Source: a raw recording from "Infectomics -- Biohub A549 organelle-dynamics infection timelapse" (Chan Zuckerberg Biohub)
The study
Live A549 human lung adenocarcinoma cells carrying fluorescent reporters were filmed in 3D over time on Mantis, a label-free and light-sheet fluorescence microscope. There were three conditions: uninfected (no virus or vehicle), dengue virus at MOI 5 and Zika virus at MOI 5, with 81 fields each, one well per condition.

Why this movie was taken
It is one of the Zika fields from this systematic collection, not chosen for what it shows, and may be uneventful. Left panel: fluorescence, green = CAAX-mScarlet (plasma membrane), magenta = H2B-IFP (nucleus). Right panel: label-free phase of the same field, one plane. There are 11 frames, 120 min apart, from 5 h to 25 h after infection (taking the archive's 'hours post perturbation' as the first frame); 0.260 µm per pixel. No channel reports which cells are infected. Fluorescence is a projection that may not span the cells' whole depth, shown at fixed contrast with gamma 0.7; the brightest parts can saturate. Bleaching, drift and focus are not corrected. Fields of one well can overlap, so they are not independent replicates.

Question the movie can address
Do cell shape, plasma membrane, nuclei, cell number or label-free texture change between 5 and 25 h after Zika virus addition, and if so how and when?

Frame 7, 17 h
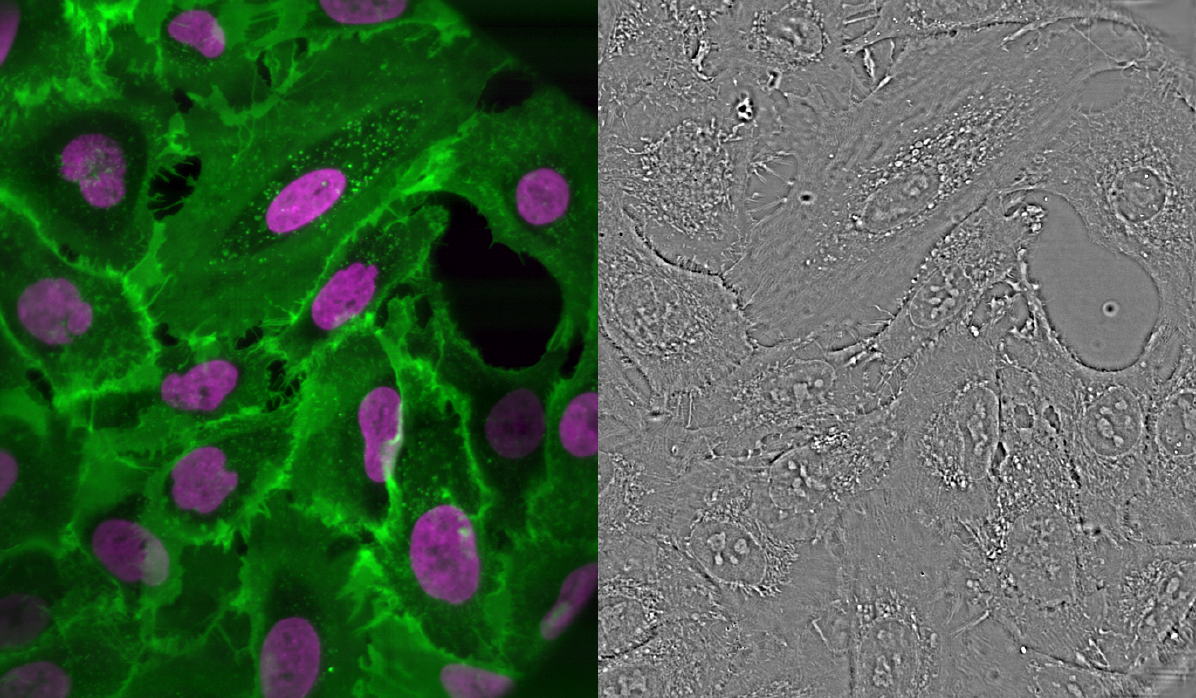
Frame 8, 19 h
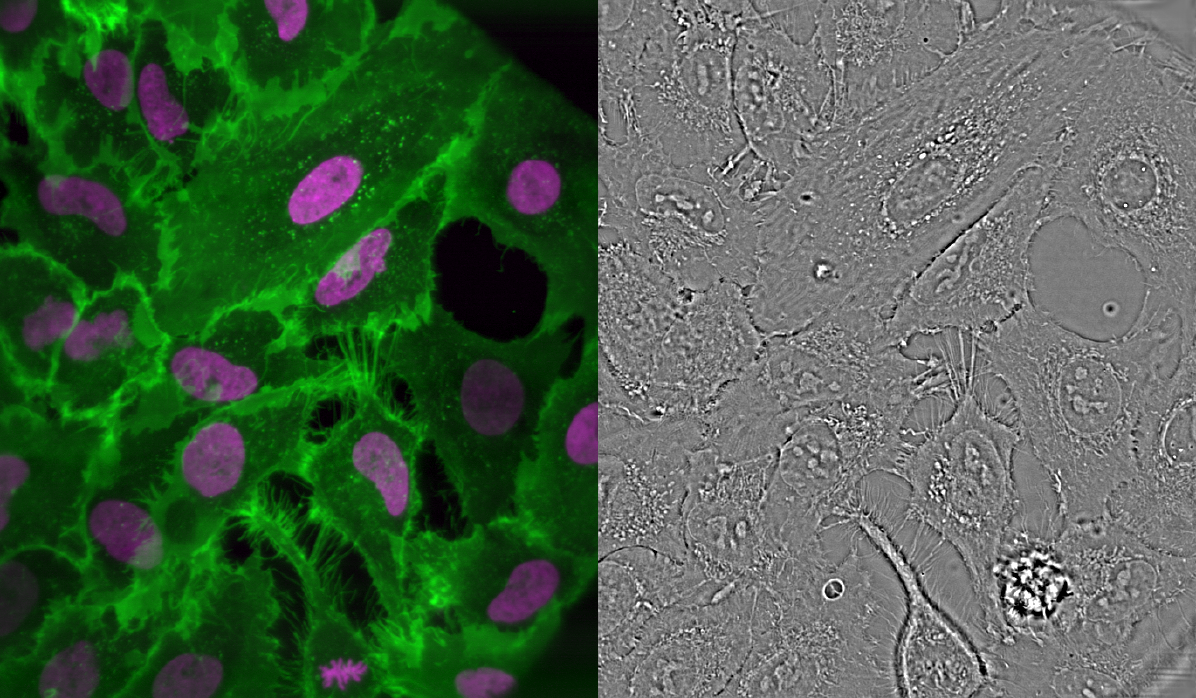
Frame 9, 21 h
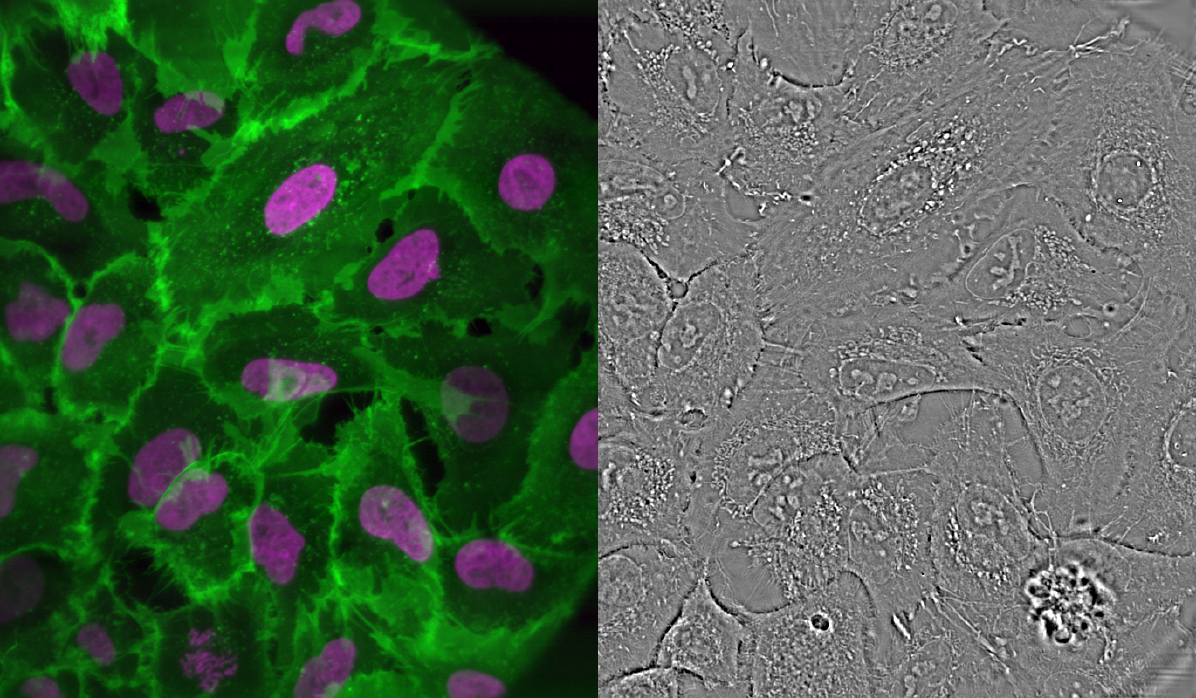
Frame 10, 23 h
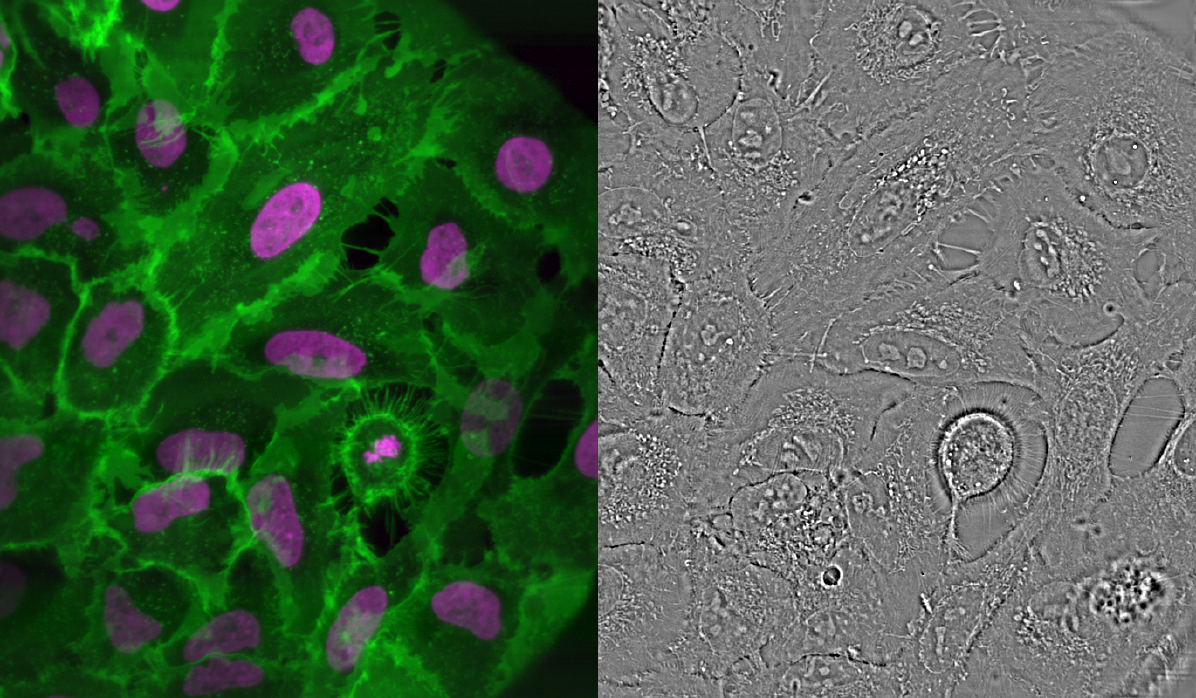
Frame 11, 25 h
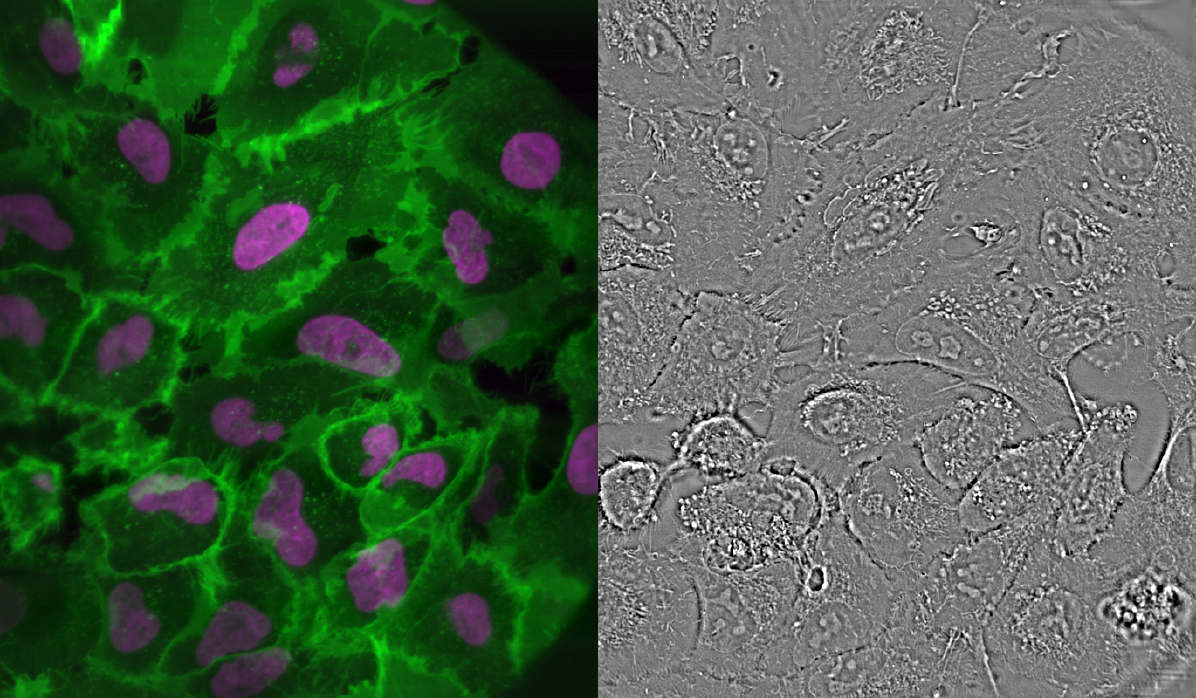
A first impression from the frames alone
Two linked refractile bodies with almost no visible H2B replace a spread cell within two hours. Seen: at 25 h, two compact phase-bright bodies joined by a thin strand stand where a flat cell was, and only a small H2B remnant is visible. Known: apoptotic fragments usually keep condensed, bright H2B, and late mitotic daughters carry bright compact H2B, so neither fits easily unless the chromatin lies above the imaged depth. Inference: the cell is detaching or has died with chromatin loss. The timing matches the onset of rounding near 24 h reported for Zika-infected A549 cells, but no marker shows that this cell is infected.

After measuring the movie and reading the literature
Probably a dividing cell, not chromatin loss
The two linked round bodies at 25 hours are most likely daughters of an ordinary division whose DNA lies above the imaged layer, because both similar pairs that could be followed in another field had normal nuclei two hours later.

Two decisive tests cannot be run here: later frames and the upper planes of the stack. What follows for this single cell is inference from cells that could be followed.

The observation is real. A flat cell with one edge-cut nucleus at 23 h is replaced at 25 h by two compact bodies joined by a strand. One has an H2B spot with 22% of the visible mother signal; the other has none above cytoplasm.

The claim that mitosis does not fit is not supported. In a second Zika field, 2 of 2 similar pairs were divisions. At 11 h one pair showed about 15% of the mother's H2B, and at 13 h two spread cells with nuclei stood there. At 21 h another showed about 4%, nearly all in one body; two nuclei were back at 23 h and together held 98% of the mother's signal at 25 h. An uninfected cell rounded at 23 h with about 1% of its H2B visible and had nuclei again at 25 h; whether it divided is not settled, and it is cut by the edge. So in 3 of 3 followed cells H2B was out of view, not lost. The projection can therefore produce the reported absence; that it does so because tall cells rise above the slab is the likely mechanism but was not tested in z.

Phase texture agrees: SD 48 and 55 for the query, 37-68 for 10 mitotic or rounded bodies, 68-97 for 11 views of dead or floating bodies. Several of those views are the same body at different times, classes were assigned by eye, and they meet at 68.

Against my reading: 5 of 5 prometaphase or metaphase figures show bright H2B, so only some mitotic stages or heights hide it. In 5 of 11 views dead or floating bodies also lack H2B, so its absence cannot exclude death. The query pair is farther apart than the two followed pairs, and its right body has no spot at all. Hence 88% division, 8% death or detachment, 1% virus-driven chromatin loss.

Both followed pairs were in one Zika field; no pair was noticed in three uninfected movies, and rates were not compared. Nothing here tests an effect of Zika. Zika-infected A549 layers do round from around 24 hpi (PMC9431523), but without an infection marker this event is no evidence for it. The process is textbook mitotic exit (PMC7614879); the record has no paper. The remaining lesson is practical: do not score nuclear loss in rounded cells from this projection alone.

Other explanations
1. Apoptosis or detachment, with or without Zika: about 8%. For: rounding, 25 h, and several dead or floating bodies also show little H2B in the projection (5 of 11 views with p99 below 8), so absent H2B does not argue against death. Against: the query lacks the coarse blebbed texture of those bodies. Needs a caspase or permeability marker; none here.
2. Two unrelated rounded cells, one entering at the image edge: about 3%. Against: joining strand, one cell before.
3. True chromatin loss caused by Zika: about 1%. Against: the look was reversible in 3 of 3 followed cells, one of them uninfected. No infection marker exists.

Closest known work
PMC7614879 (passages opened), nearest: mitotic cells round, keep retraction fibres, and daughters respread into the mother's footprint. Same process; MCF10A, 5-min sampling, no infection. Nothing biological is left as new; what remains is a dataset caution about H2B in rounded cells.
PMC9431523 (passages opened): impedance of Zika-infected A549 declines from around 24 hpi with more rounding. Same virus and cell line; population measure, does not identify this cell.
PMC7349056 (seen in search only): Zika-induced A549 death and RIG-I; no matching single-cell event in the opening seen.

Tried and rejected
Automatic phase-texture scan: unspecific (edges trigger it) and output truncated; not used. H2B level as a test of dead versus mitotic: dropped, since some members of both classes lack it. First phase comparison used unequal boxes; repeated with equal ones. Whole-field focus or bleaching: rejected, though dark horizontal bands cross the area. Searches for a Zika-specific mitotic or chromatin-loss account returned no match. Dengue movie not opened (limit of five).

